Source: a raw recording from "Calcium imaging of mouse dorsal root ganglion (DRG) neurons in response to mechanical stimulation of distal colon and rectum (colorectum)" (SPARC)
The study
The authors image calcium in mouse dorsal root ganglia (DRG, T12 to S1) kept ex vivo and still connected to the colorectum, to characterise how colorectal sensory neurons respond to mechanical and chemical stimuli and where they lie.

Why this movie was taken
It is one of many recordings in a collection covering distension, mucosal shear and chemicals, not chosen for what it shows. It is the S1 DRG of a male, 20.7 weeks, zymosan group (treatment details not given). VGLUT2 sensory neurons express GCaMP6f (brighter when calcium rises); few of a ganglion's neurons serve the colon. The stimulus, read from the file name, is fluid flow along the colorectal lining; onset times are not recorded. "Lyr2" is probably a second focal layer (unsure). Top: widefield fluorescence, reduced in size. Bottom: same field, aligned, each spot's rise over baseline relative to its surroundings (black none, white 4%), lightly smoothed; it hides field-wide changes, and movement, focus shifts or debris can light it up. Rings or crescents during shifts are probably dust. 175 frames, 0 to 34.8 s, one in 12 kept, so brief events can be missed. The listed frame rate does not fit this file; scale unknown.

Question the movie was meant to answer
Do any neurons in this ganglion change their calcium signal during mucosal shear, and if so which, when and where?

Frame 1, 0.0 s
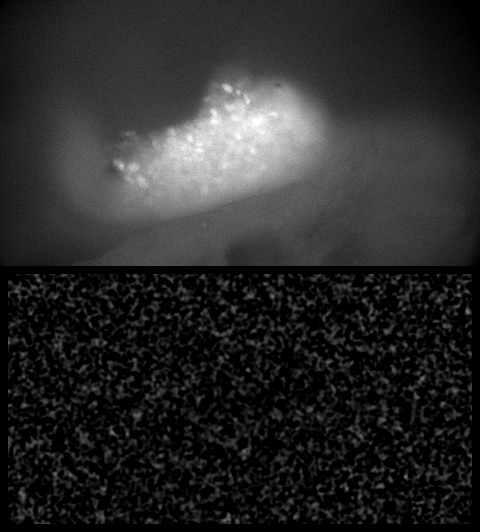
The S1 dorsal root ganglion holds the cell bodies of sensory neurons, including a minority whose peripheral axons end in the colorectum. When flow shears the mucosa, mechanically sensitive endings there should depolarise and fire. Those spikes travel up the nerve, and where they invade the soma they open voltage-gated calcium channels, so GCaMP6f in VGLUT2 neurons brightens within a fraction of a second and fades more slowly as calcium is cleared. A responder should therefore appear as one soma-sized spot, not a wave, because DRG somata have few synapses on one another. Zymosan is commonly used to inflame the colon and sensitise its afferents, but one recording cannot test that.

At this moment the ganglion appears to be at rest. Many rounded somata stand out along its upper edge and at one end, with a hazier glow from cells deeper or out of focus. Their brightness reflects GCaMP6f expression, resting calcium and focus together, so bright cells are not necessarily active ones. The relative-change map shows only fine speckle, equally outside the ganglion, so no neuron stands above its baseline. Whether shear has begun is unknown, and a uniform rise across the ganglion would be hidden.

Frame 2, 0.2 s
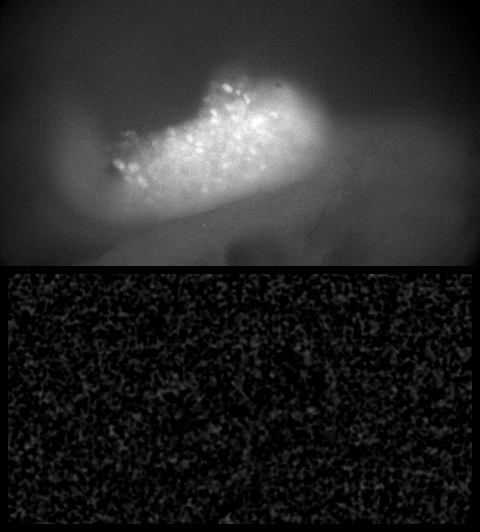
The ganglion stays quiet over these 0.2 s: the same somata stand out along its upper edge and at one end, and none rises above its baseline. The speckle in the relative-change map is fainter, but equally so over the ganglion and the empty background, so it reflects camera noise and averaging rather than calcium falling in any cell.

No neuron visible in this focal layer is therefore firing strongly enough to load its soma with detectable calcium. Either shear has not yet reached the mucosal endings, or no colorectal neuron in this layer has responded so far. A single spike could also be missed, since in sensory somata it usually raises GCaMP6f only slightly, and widefield haze from neighbouring cells dilutes that rise further. This stretch serves as a resting reference for the neurons, though a short one.

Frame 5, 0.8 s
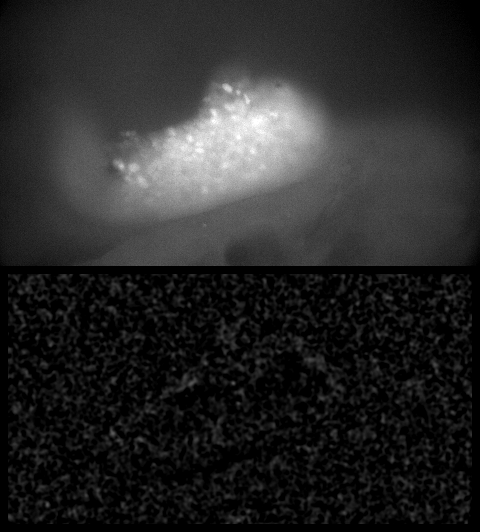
No sensory neuron has yet given a calcium response, and the ganglion is holding still. Between 0.2 and 0.8 s, faint relative-change patches gather along its upper margin, around the bright protruding cluster and at the shoulder of its rounded end, while a thin strip along the opposite margin darkens. They lengthen along the outline rather than filling one soma, and stay far below the top of the 4% scale.

Gain on one edge with loss on the other is what a small offset of the whole ganglion from its baseline position would produce. Yet the bright somata do not move measurably during this interval, so the pattern probably reflects where the ganglion sits compared with its average place in the recording, not a tug happening now. Firing neurons should instead brighten as separate round spots, each with its own rise and decay. Nothing here marks an onset of shear.

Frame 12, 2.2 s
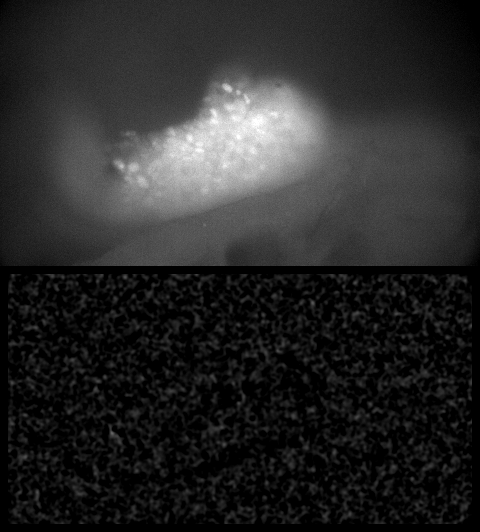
The ganglion keeps still from 0.8 to 2.2 s, and no sensory neuron shows a convincing calcium response. The faint patches along the upper margin and rounded shoulder weaken, but the bright somata stay where they were, so this is fluctuation in a weak edge pattern and not tissue settling back after a shift.

A thin streak at the narrow end, where bright somata border a dark gap, is recognisable from about 1.2 s and persists to 2.2 s. It stays dim and slender and does not fill out into a round cell body. A sharp bright-dark border like this turns the smallest offset from the baseline position into an apparent gain, so that is the likelier cause; a weak rise in the adjacent neuron cannot be ruled out. The strip along the opposite margin is still dark, which fits the same small, steady offset.

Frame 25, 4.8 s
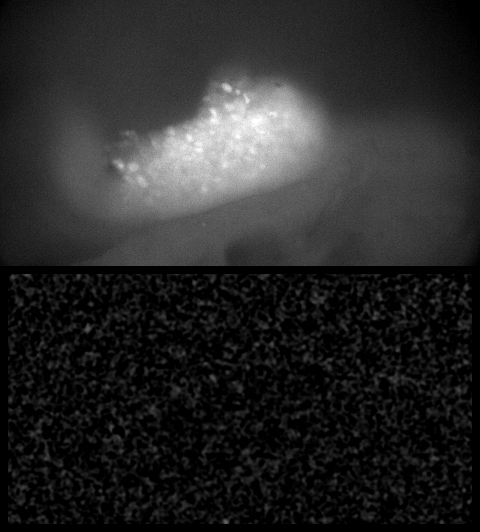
The whole ganglion is suddenly displaced at about 4.6 s, the first physical event in the recording, while its sensory neurons remain at rest. Until 4.4 s the bright somata hold still; then within one or two frames they and the surrounding tissue move together by just under a tenth of a soma's width, and the field dims by about one to two per cent. The ganglion is tethered to the colorectum by its nerve, so a pull from the gut or a change in the bath could do this. Companion shear and distension recordings of this ganglion jump at nearly the same moment, so it probably marks the stimulus being switched on, here the start of flow, although nothing in the frames reports flow directly.

No soma answers at once. The edge streak at the narrow end and the dark strip along the opposite margin weaken as the ganglion moves, which confirms that they reflected its position and not calcium entry. At 4.8 s a faint fleck coincides with a bright soma on the upper margin, but flecks just as strong appear outside the ganglion, so it does not count as a response.

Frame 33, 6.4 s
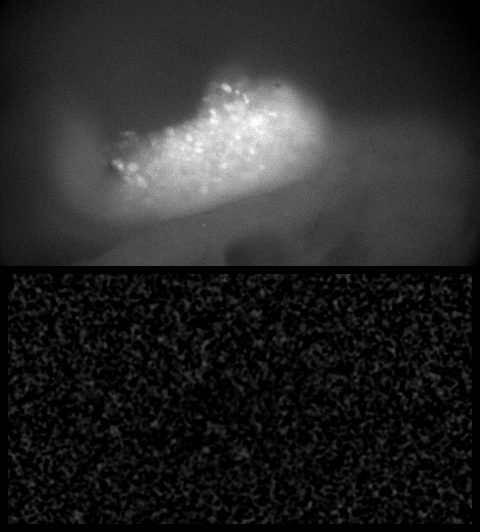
The sensory neurons stay quiet from 4.8 to 6.4 s while the ganglion continues to be moved about. It wavers in its new position until about 6 s and then starts to slide further the same way, so it is not back at its baseline place. This fits tissue adjusting to a pull or to changed flow. If flow did start with the jump near 4.6 s, the mucosal endings served by this layer have not yet driven any soma to fire detectably.

The fleck at the bright upper-margin soma recurs at the same place, as a thin slanting sliver, until about 5.6 s and is lost by 5.8 s. It never fills the round cell body or climbs above the strongest background speckle, so movement of that cell's sharp edge is the likelier cause, although a very weak calcium rise cannot be excluded. A faint crescent beside the dark gap at the narrow end also vanishes after 5.0 s, as expected while that border is shifting.

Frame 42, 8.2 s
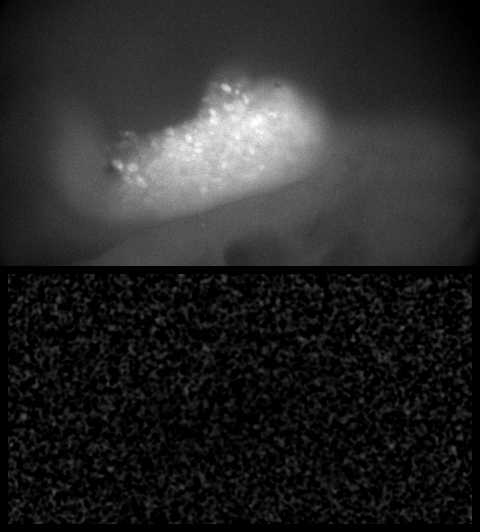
A deeper neuron near the lower margin may give a brief calcium transient at about 7 s; the rest of the ganglion's visible neurons stay at rest from 6.4 to 8.2 s. A faint fleck just inside the lower margin is recognisable from about 6.8 to 7.2 s, roughly 1.5% over its surroundings, and has faded by about 8 s. A rise and fall within about a second could fit a few spikes, and the soft outline with no sharp soma beneath it would suit a cell below the focal plane. In local contrast it is the strongest soma-sized change in the ganglion during this interval.

The ganglion is still completing its slide until about 7 s, by now roughly a tenth of a soma's width from where it began, and the fleck lies close to a margin. Motion therefore remains a real alternative, and one event is not enough to settle it. If flow began near 4.6 s, this candidate follows by two to three seconds, but spontaneous firing would look the same.

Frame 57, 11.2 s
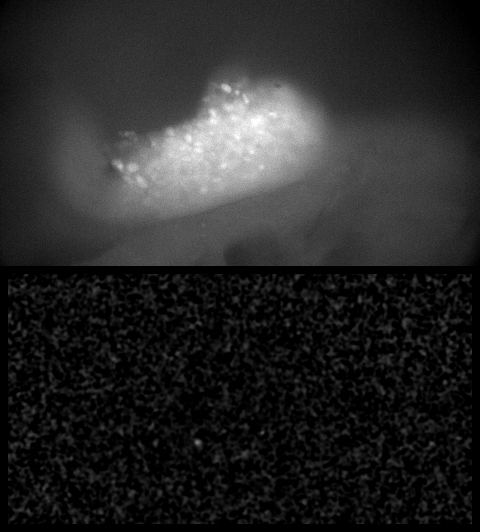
One sensory neuron now appears to be taking up calcium, the first clear response in this recording. A compact, roughly soma-sized spot emerges within the ganglion's body, somewhat below its midline. Its fluorescence begins to climb at about 9.4 s, is unmistakable by 10.8 s and reaches roughly 2.7% over its surroundings at 11.2 s. The ganglion has held its displaced position steadily since about 7 s, so a rise confined to one place favours calcium entry over movement. The climb over nearly two seconds suggests several spikes summing in the soma rather than one. No distinct bright cell body is obvious there in the raw fluorescence, so the neuron is probably dim or deeper, with haze diluting its rise.

A much smaller fleck sits on a small bright soma nearer the rounded end at 10.8 s; a sharp-edged cell in a displaced ganglion can produce this without firing. If the jump near 4.6 s marks flow onset, the responding neuron starts about five seconds later. That would be slow for a direct mechanical response, so delayed recruitment and spontaneous firing are both possible.

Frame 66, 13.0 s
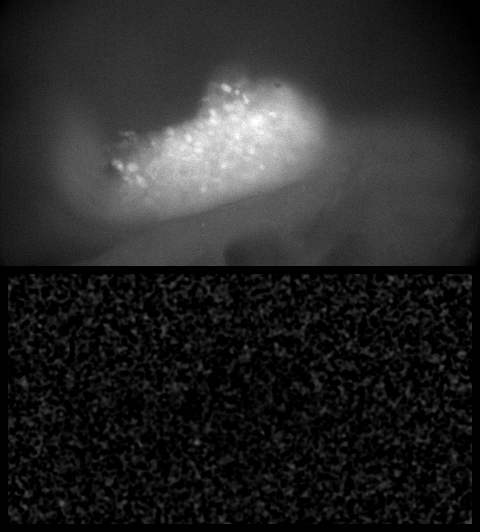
The responding neuron's calcium sags and then drops briefly, so its firing has probably slowed or paused for a moment. Its rise, about 2.6% at 11.6 s, falls to around 1.6–2.2% between 12.0 and 12.6 s, dips to near baseline only at 12.8 s, and is already recovering at 13.0 s. The low point lasts a single frame, so it is not evidence that the discharge ended. The spot stays in one fixed place while the ganglion holds its position, which strengthens the case for a real calcium signal over movement; the uncertain frame timing prevents a firm decay time.

A dimmer, softer patch appears nearer the lower margin at 11.6 s, lingers at 11.8 s and fades by about 12 s. It lies at the same site as the brief fleck near 7 s, and this time no displacement accompanies it. That makes a deeper, out-of-focus neuron firing in short bursts a reasonable second candidate, though its outline does not resolve one soma. Neither cell's activity reveals whether it is driven by shear or spontaneous.

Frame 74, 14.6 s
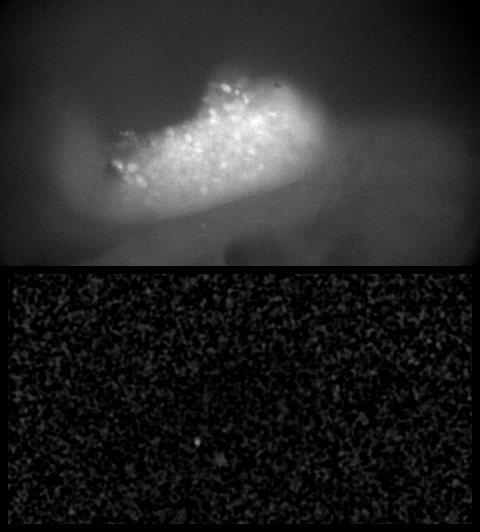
The responding neuron is taking up calcium again, so its firing has resumed after little more than a momentary pause. The signal is back to about 2.8% over its surroundings by 13.2 s and holds as a compact spot in the same place through 14.6 s, when it is close to 3%. The ganglion keeps its displaced position steadily, and a signal that sags and returns at one small site fits varying discharge in a single soma better than movement.

This favours maintained, uneven firing over a rapidly adapting burst. It could be a slowly adapting afferent under continuing flow, or a spontaneously active neuron; the frames do not report flow and cannot separate them.

The softer patch nearer the lower margin returns at 14.0 to 14.6 s, at the same site as at 7 and 11.6 s. Recurrence at one fixed place, with no matching movement of the ganglion, makes a deeper, out-of-focus second neuron more plausible. At only 1–2% and without a clear outline, it remains unproven.

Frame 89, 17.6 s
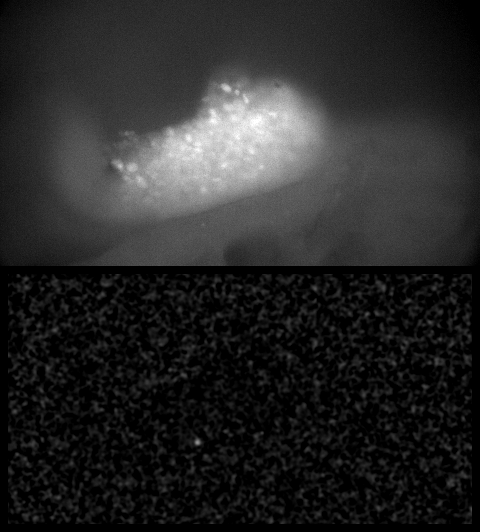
The responding neuron is holding its calcium above baseline, so it is probably firing steadily or in bursts too close together to separate. Its compact spot stays in one place from 14.6 to 17.6 s at about 2–3.5% over its surroundings, with its highest value near 17.4 s and no repeat of the drop at 12.8 s. GCaMP6f in a soma that had stopped firing should usually decay well within this time, so continued spike-driven calcium entry is the likeliest explanation, though the uncertain frame timing limits that argument.

This looks more like slowly adapting activity during lasting shear, or ongoing spontaneous discharge, than a single brief response. Since the ganglion's position drifts only imperceptibly, displacement of a bright structure cannot account for the earlier rise and sag.

The softer patch near the lower margin remains up to about 15.0 s, then returns only faintly around 16 to 17 s. It behaves differently from the responder beside it, so if it is a neuron, the two are not firing in step. No other soma joins in.

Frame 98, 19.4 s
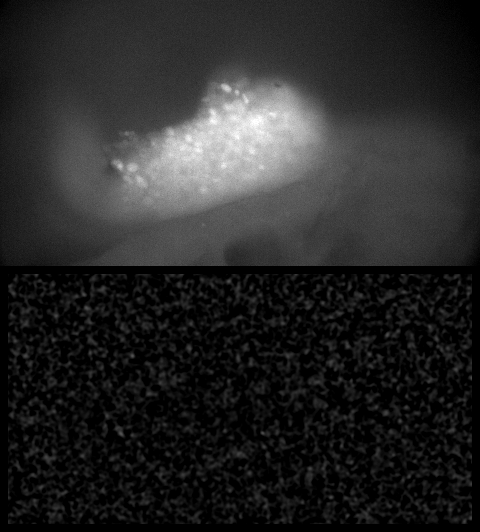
The responding neuron now clears most of its calcium, so its sustained firing has probably stopped or become sparse. Its rise eases to about 2–2.5% from 18.0 s, is still present at 19.0 s, then drops sharply at 19.2 s to about 1%, leaving a weak remnant at 19.4 s. The ganglion does not move at this moment, so the fall reflects the cell and not the end of the displacement that came before the response. Adaptation or a pause in spontaneous firing could explain it; the steady displacement gives no sign that flow has been switched off.

The softer patch nearer the lower margin gives its strongest flare at 18.4 s, about 2% over its surroundings, dims at 18.8 s and is gone by 19.2 s. This is the same site that rose near 7, 11.6 and 14.4 s, and at that moment it is the strongest soma-sized change in the ganglion. A deeper, blurred second neuron firing in short bursts is now probable, although its cell body is never resolved.

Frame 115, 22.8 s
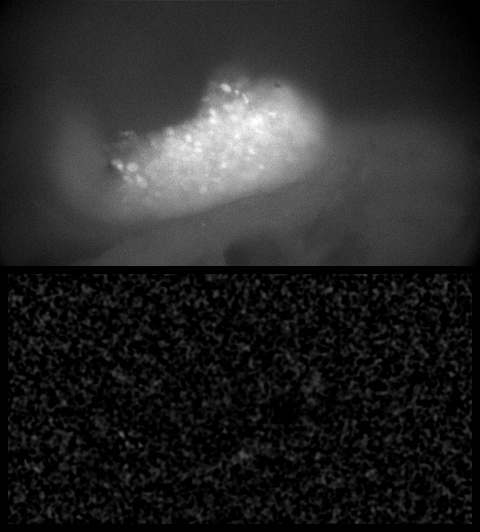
The responding neuron finishes clearing its calcium and then stays quiet. A weak remnant, briefly nearly 2% at 19.8 s, sinks to baseline between about 20 and 21 s, and the compact spot does not return by 22.8 s. This gap is much longer than the drop at 12.8 s, which fits adaptation or a longer pause in spontaneous firing. The ganglion stays displaced, so nothing suggests that the stimulus has ended.

A slight focus change may be under way, since fine detail sharpens a little after about 20 s while the ganglion keeps its place. A diffuse haze comes and goes near the rounded end, faint at 20.6 s and again at 22.8 s, when flecks reappear among the bright somata at the narrow end. Weak changes at opposite ends, without round outlines, suggest focus or motion more than separate neurons firing.

Patches also appear along the lower margin at 21.2 and 22.8 s, but both are broad and lie a few soma widths from the site that flared until 18.4 s. They are probably part of the same edge change, and the probable second neuron itself is quiet.

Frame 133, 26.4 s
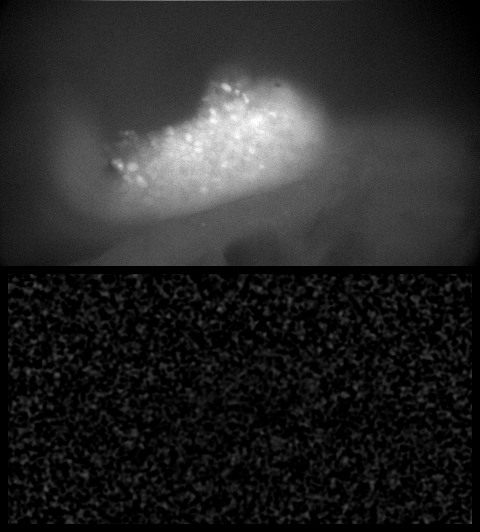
The responding neuron stays silent from 22.8 to 26.4 s, with no compact spot returning at its site, so about six seconds have passed without sustained calcium entry. That matches the length of its plateau and fits adaptation or spontaneous firing that has lapsed. No other soma takes over, so nothing suggests recruitment of further neurons in this layer.

A broad patch lies along the lower margin at 24.0 s, where one appeared at 22.8 s and a few soma widths from the site that flared earlier. Faint flecks appear at the shoulder of the rounded end at the same time, and by 24.6 s only a dim streak remains further along the margin, so a small focus or edge change is likelier than firing.

The ganglion has stayed displaced by about a tenth of a soma's width throughout, and only at 26.4 s does it begin to jerk. The neuron therefore fell silent well before this, so its quieting was not caused by the tissue returning to its original place.

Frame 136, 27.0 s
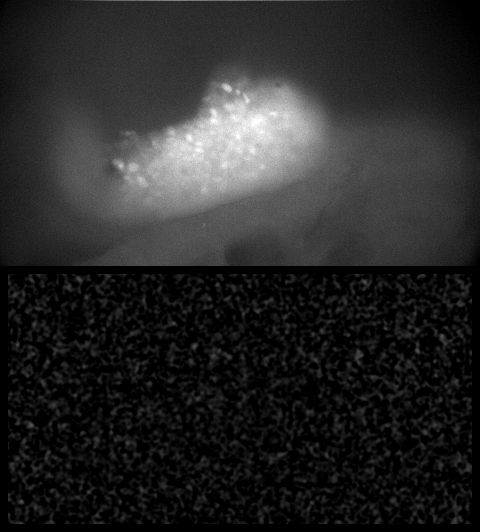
The ganglion springs most of the way back toward its original place from 26.4 to 27.0 s, while its sensory neurons stay at rest. It undoes roughly three-quarters of its sideways displacement within about half a second, and the field brightens by nearly one per cent as it does so. This mirrors the jump near 4.6 s, and the companion shear recording of this ganglion shows the same return at nearly the same time. It probably marks flow being switched off, although the frames do not report flow itself.

No soma fires at this transition in a way that stands out, so there is no sign of an off-response. The earlier responder flickers for a single frame at 26.6 s, during the movement, which does not count as renewed firing. The probable second neuron near the lower margin also stays quiet. The strongest fleck, at 27.0 s, lies just beyond the rounded end, where there is no distinct cell body, and is no larger than ordinary speckle.

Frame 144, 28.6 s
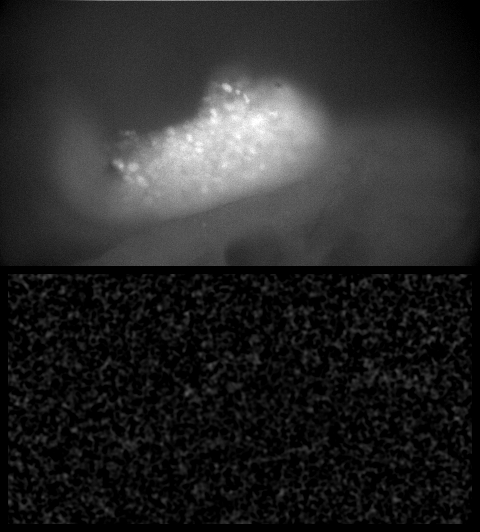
The sensory neurons stay at rest from 27.0 to 28.6 s, and the ganglion holds its new position after springing back. The neuron that fired earlier shows no returning spot, so it has been quiet for about eight seconds. Because it fell silent some six to seven seconds before the likely end of flow, the end of shear is a poor explanation for its silence; adaptation or a lapse in spontaneous firing fits better.

From about 28.0 s, a faint, broad haze gathers outside the ganglion, along the edge of the blurred tissue beyond its rounded end. By 28.6 s a thin streak also follows the ganglion's lower margin, and weak flecks lie near its upper edge. The bright somata do not move sideways, so a slight focus change or movement of the neighbouring tissue explains these signals better than calcium entry. The flecks barely exceed the background speckle and do not count as new responders.

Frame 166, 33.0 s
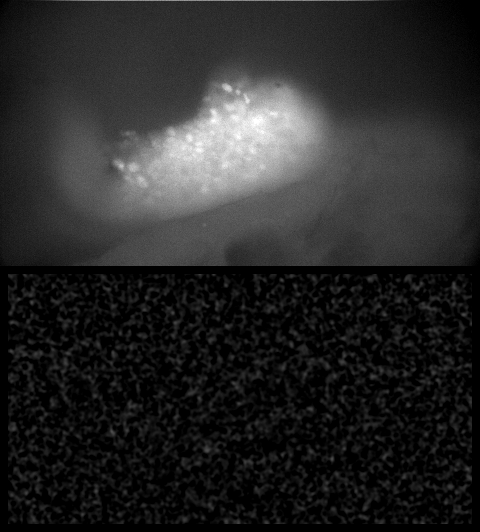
The sensory neurons remain at rest from 28.6 to 33.0 s, and the border signals of the last note fade without any soma showing a calcium response. The haze beyond the ganglion's rounded end is still faintly present at 29.4 s, patchier at 30.0 s and largely gone by 30.8 s, while the streak along the lower margin is already gone by 29.4 s. The ganglion itself barely moves, creeping only slightly further toward its original position. Border signals that fade with no soma lighting up support a focus or surrounding-tissue change over calcium entry.

The neuron that fired earlier has now been quiet for about 12 to 13 s, longer than its whole active period. Its main discharge therefore looks like one episode that began and ended while the ganglion was displaced, consistent with a slow shear response but equally with a spontaneous episode. At 33.0 s, faint flecks beside the dark gap and in the ganglion's lower half barely exceed the speckle, so they do not count as renewed firing.

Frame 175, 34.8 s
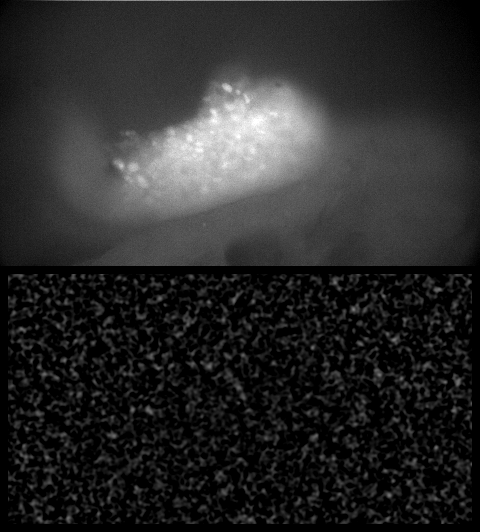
The responding neuron may take up a little calcium again near the end, but the ganglion shows no sustained response from 33.0 to 34.8 s. A small spot first rises next to the earlier responder at 33.0 to 33.8 s, at a neuron that fires brief transients in a companion distension recording. The signal then appears at the earlier responder's own site and lasts until about 34.4 s, at roughly 1.5%, half its former plateau. The ganglion is steady, and these are the two strongest soma-sized changes after it sprang back, so weak, brief spontaneous firing in both cells is plausible but not certain. At 34.8 s a thin slanting streak near the upper cluster fits movement better than a filled soma, and speckle strengthens everywhere, so it is noise.

Overall, one neuron below the midline gave a credible, uneven response from about 9.4 to 20 s, and a probable deeper neuron near the lower margin gave short bursts between about 7 and 18.6 s. Both fall within the period when the ganglion was displaced, probably by flow. Neither is locked to its start or end, so shear and spontaneous discharge still cannot be separated.

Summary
Colorectal sensory neurons turn mechanical force on their mucosal endings into spikes. Spikes invading the soma admit calcium, which GCaMP6f reports in VGLUT2 neurons. The ganglion held still until about 4.4 s, jumped at 4.6 s, slid further until about 7 s, stayed displaced by roughly a tenth of a soma's width, and sprang most of the way back at 26.4–27.0 s. A companion shear recording of the same ganglion moves at nearly the same times, so this probably marks flow on and off. One neuron below the midline took up calcium from about 9.4 s, dipped for a single frame at 12.8 s, stayed 2–3.5% up until about 19.0 s and was back at baseline by about 20–21 s. This probably reflects sustained, uneven firing. A softer patch near the lower margin flared at one fixed site near 7, 11.6, 14.4 and 18.4 s, probably a deeper neuron firing in bursts. Later lower-margin patches lay elsewhere and fit focus or edge changes. The first neuron may have risen weakly again at 33.4–34.4 s. Seconds are nominal because the frame rate is uncertain.

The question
The movie answers partly. One neuron in the ganglion's lower half changed its calcium signal, from about 9.4 to 20 s. The compact spot at 14.6 and 17.6 s shows it best, against its absence at 4.8, 26.4 and 30.8 s; a second, blurred neuron near the lower margin is probable and clearest at 18.4 s. The ganglion was steady while the first neuron rose and fell, which favours calcium over movement. Shear as the cause is possible but not shown. The activity lies inside the probable flow period, but starts about five seconds after its beginning and ends about six seconds before its end. In the companion shear recording the same neuron also rises, but only from about 20 s, and it stays up after the ganglion returns; in the distension recording of this layer it shows no comparable rise. Deep, weakly labelled or VGLUT2-negative responders, very brief events and uniform changes could be missed.

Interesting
1. The same neuron was active in two shear recordings and not clearly in distension at this layer. That fits a mucosal afferent, a class defined by responding to shear but not distension and found in the S1 ganglion (PMC6513768). Its very different delays, about 5 and 15 s after the jump, argue against a simple mechanical response and leave slow recruitment or spontaneous episodes open. I am confident of the time course, not its cause. Repeated, time-stamped flow with no-flow controls would test it.

2. The responder had no obvious bright soma, whereas many bright neurons stayed silent. It may lie deeper or have low resting calcium or reporter expression; resting brightness may therefore be a poor guide to responsiveness. My confidence is moderate for the mismatch, low for its cause. Focal stacks, retrograde colon labelling and a final high-potassium stimulus would help.

3. The lower-margin site, the responder and a neuron between them that fires during a distension recording lie within a few soma widths of each other. They could be neighbouring afferents, or cells influenced by satellite glia, whose gap-junction coupling rises with colonic inflammation (PMC4602093). The lower-margin bursts were not in step with the responder, which does not favour direct coupling. Confidence is low. Confocal imaging and colon tracing should come first; gap-junction blockers could then test coupling.

